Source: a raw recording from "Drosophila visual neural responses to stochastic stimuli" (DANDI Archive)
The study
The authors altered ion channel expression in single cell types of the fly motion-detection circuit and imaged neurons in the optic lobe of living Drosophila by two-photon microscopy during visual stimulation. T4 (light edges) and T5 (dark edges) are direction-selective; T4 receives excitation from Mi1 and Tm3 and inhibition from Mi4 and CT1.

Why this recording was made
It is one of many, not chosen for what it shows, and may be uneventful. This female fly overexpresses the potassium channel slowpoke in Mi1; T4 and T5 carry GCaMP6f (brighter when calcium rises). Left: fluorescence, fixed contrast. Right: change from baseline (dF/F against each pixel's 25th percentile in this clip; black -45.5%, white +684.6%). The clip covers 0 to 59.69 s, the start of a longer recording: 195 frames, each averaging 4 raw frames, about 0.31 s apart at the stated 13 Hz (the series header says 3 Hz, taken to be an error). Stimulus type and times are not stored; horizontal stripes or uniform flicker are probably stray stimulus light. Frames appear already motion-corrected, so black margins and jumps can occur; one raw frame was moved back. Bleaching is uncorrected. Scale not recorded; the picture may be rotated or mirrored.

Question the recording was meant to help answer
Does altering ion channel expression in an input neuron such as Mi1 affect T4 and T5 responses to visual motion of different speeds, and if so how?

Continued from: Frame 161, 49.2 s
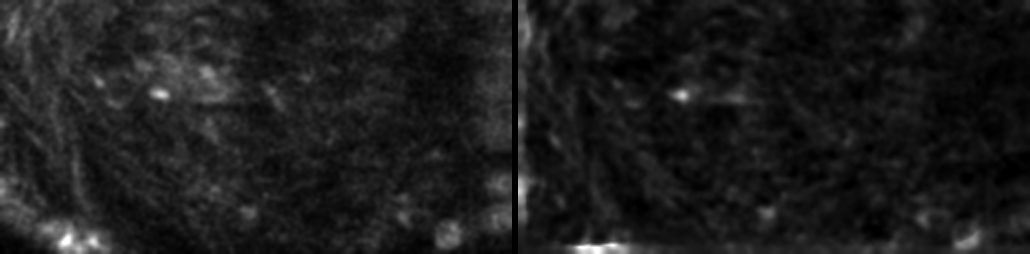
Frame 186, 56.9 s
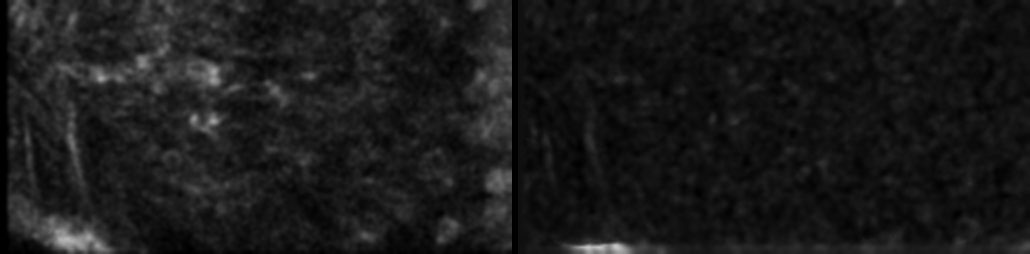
T4 and T5 stay near baseline, while the brain probably drifts back to a plane and position it has often occupied. The swelling that stood out at 49.2 s loses about half of its dF/F by 50.5 s but remains visible at nearly the same place. It brightens again at 53.2 to 53.5 s, as the tissue briefly resembles its arrangement just after 49.2 s, and is faint by 54.2 s. Its signal thus follows the plane, which favours displacement over a calcium response.

From 52.9 to 54.5 s the ringed soma also fades, as a small pair of lobes emerges deeper in the neuropil. A short oblique process, sharp from 50.5 to 54.5 s, then weakens, while the steep neurite strengthens by 56.9 s. Another probable soma at the far edge becomes rounder as the margins shift. This gradual exchange fits drift, and the nearly flat dF/F suggests the structures now in view resemble those setting each pixel's baseline.

No activity passes from site to site, so slowpoke's effect remains untested.

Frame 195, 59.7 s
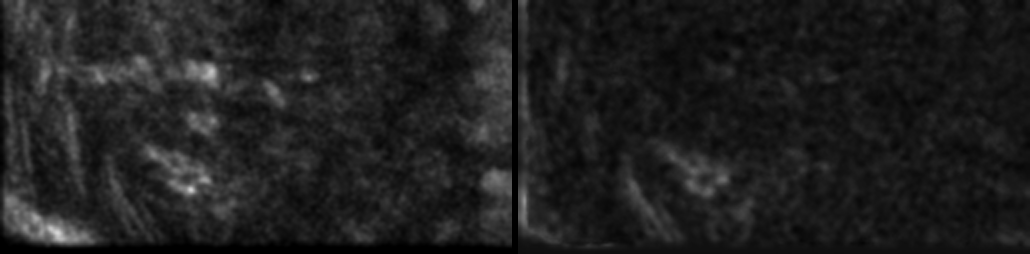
T4 or T5 processes begin another bout of calcium activity just as the clip ends, and it repeats the first one. They stay near baseline through 58.8 s, while the long-standing cluster, the small pair of lobes and the swellings keep their places. At 59.1 s a few puncta light up near the field margin, at 59.4 s a group deeper in the neuropil takes over, and by 59.7 s a lobed, hook-shaped group nearer the long-standing cluster is brightest, its dF/F up by about 250 per cent. The cluster and lobes barely change, so local calcium entry is more likely than wholesale displacement.

These three steps closely match those at 11.1, 11.4 and 11.7 s, exactly 48 s earlier, in place, order and direction. Two oblique fibres beside the group also brighten where fibres did then, so they are probably its neurites. Such a repeat is hard to explain by chance movement and fits the same visual edge shown again.

The end of the bout cannot be checked. Without stimulus speeds, separated T4 and T5 signals or a control fly, slowpoke's effect remains untested.

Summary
T4 and T5 compute the direction of moving light and dark edges, respectively. Their GCaMP6f signal should rise briefly in the retinotopic sites an edge crosses. In this clip they stay near baseline most of the time, interrupted by five bouts that each sweep steadily across the neuropil in one to two seconds. Those starting at 11.1 and 23.7 s advance toward the long-standing cluster. Those starting at 33.2 and 45.2 s run the opposite way, from the long-standing cluster or beyond it toward the probable cell bodies. The fifth, at 59.1 s, repeats the first step by step 48 s later and is cut off. Sweeps in one direction share a strip of neuropil, and opposite sweeps use a neighbouring one. In other work, T4 and T5 with different preferred directions end in separate lobula plate layers (PMC5582866), which this probably reflects. Two other flies with Mi1 slowpoke and two genetic controls show sweeps at nearly the same times, two of them faint in one control, so a shared visual stimulus almost certainly drives them. Between bouts the brain shifts in depth, so neurites, swellings and somata exchange and return, notably at 2–9 and 47–54 s.

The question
Not answered. T4 or T5 still give local, ordered responses to both directions with slowpoke overexpressed in Mi1, in this fly and in two others of the same genotype. Signals at one site last about 0.3–0.6 s here and 0.3–0.8 s in two controls, so no gross change shows at this sampling. Even that is limited: the two types share the indicator, and T5, which lacks direct Mi1 input, could produce any one sweep. The sweeps move at similar paces, so speed tuning is not tested, and brain movement and different imaging planes distort amplitudes. Slowpoke could make Mi1 faster or weaken its output, but these frames favour neither. An answer needs known speeds, responses split by edge polarity, and many flies per genotype.

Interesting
1. The diffuse glow of the tissue rises before or during the bouts of 11, 33 and 59 s and falls around those of 24 and 45 s, with similar timing in other flies. If this is stray screen light, bright edges (T4) drove the first set and dark edges (T5) the second. Confidence is moderate. Stored stimulus times or a photodiode trace would settle it.

2. Opposite sweeps use adjacent strips, here and in two other flies, one Mi1 slowpoke and one control. Separate lobula plate layers are the likely cause, though tilt of the plane could shift the strips. Confidence is moderate to high. Four edge directions in one fixed plane, with a layer marker, would test it.

3. Depth shifts accompany some bouts (12.9, 25.2, 46–47 s), but large ones also occur near 2 and 8 s without any. The fly may react to the stimulus, or the overlap may be chance. Confidence in a link is low. A calcium-insensitive red marker, fast volume imaging and leg tracking would separate these.

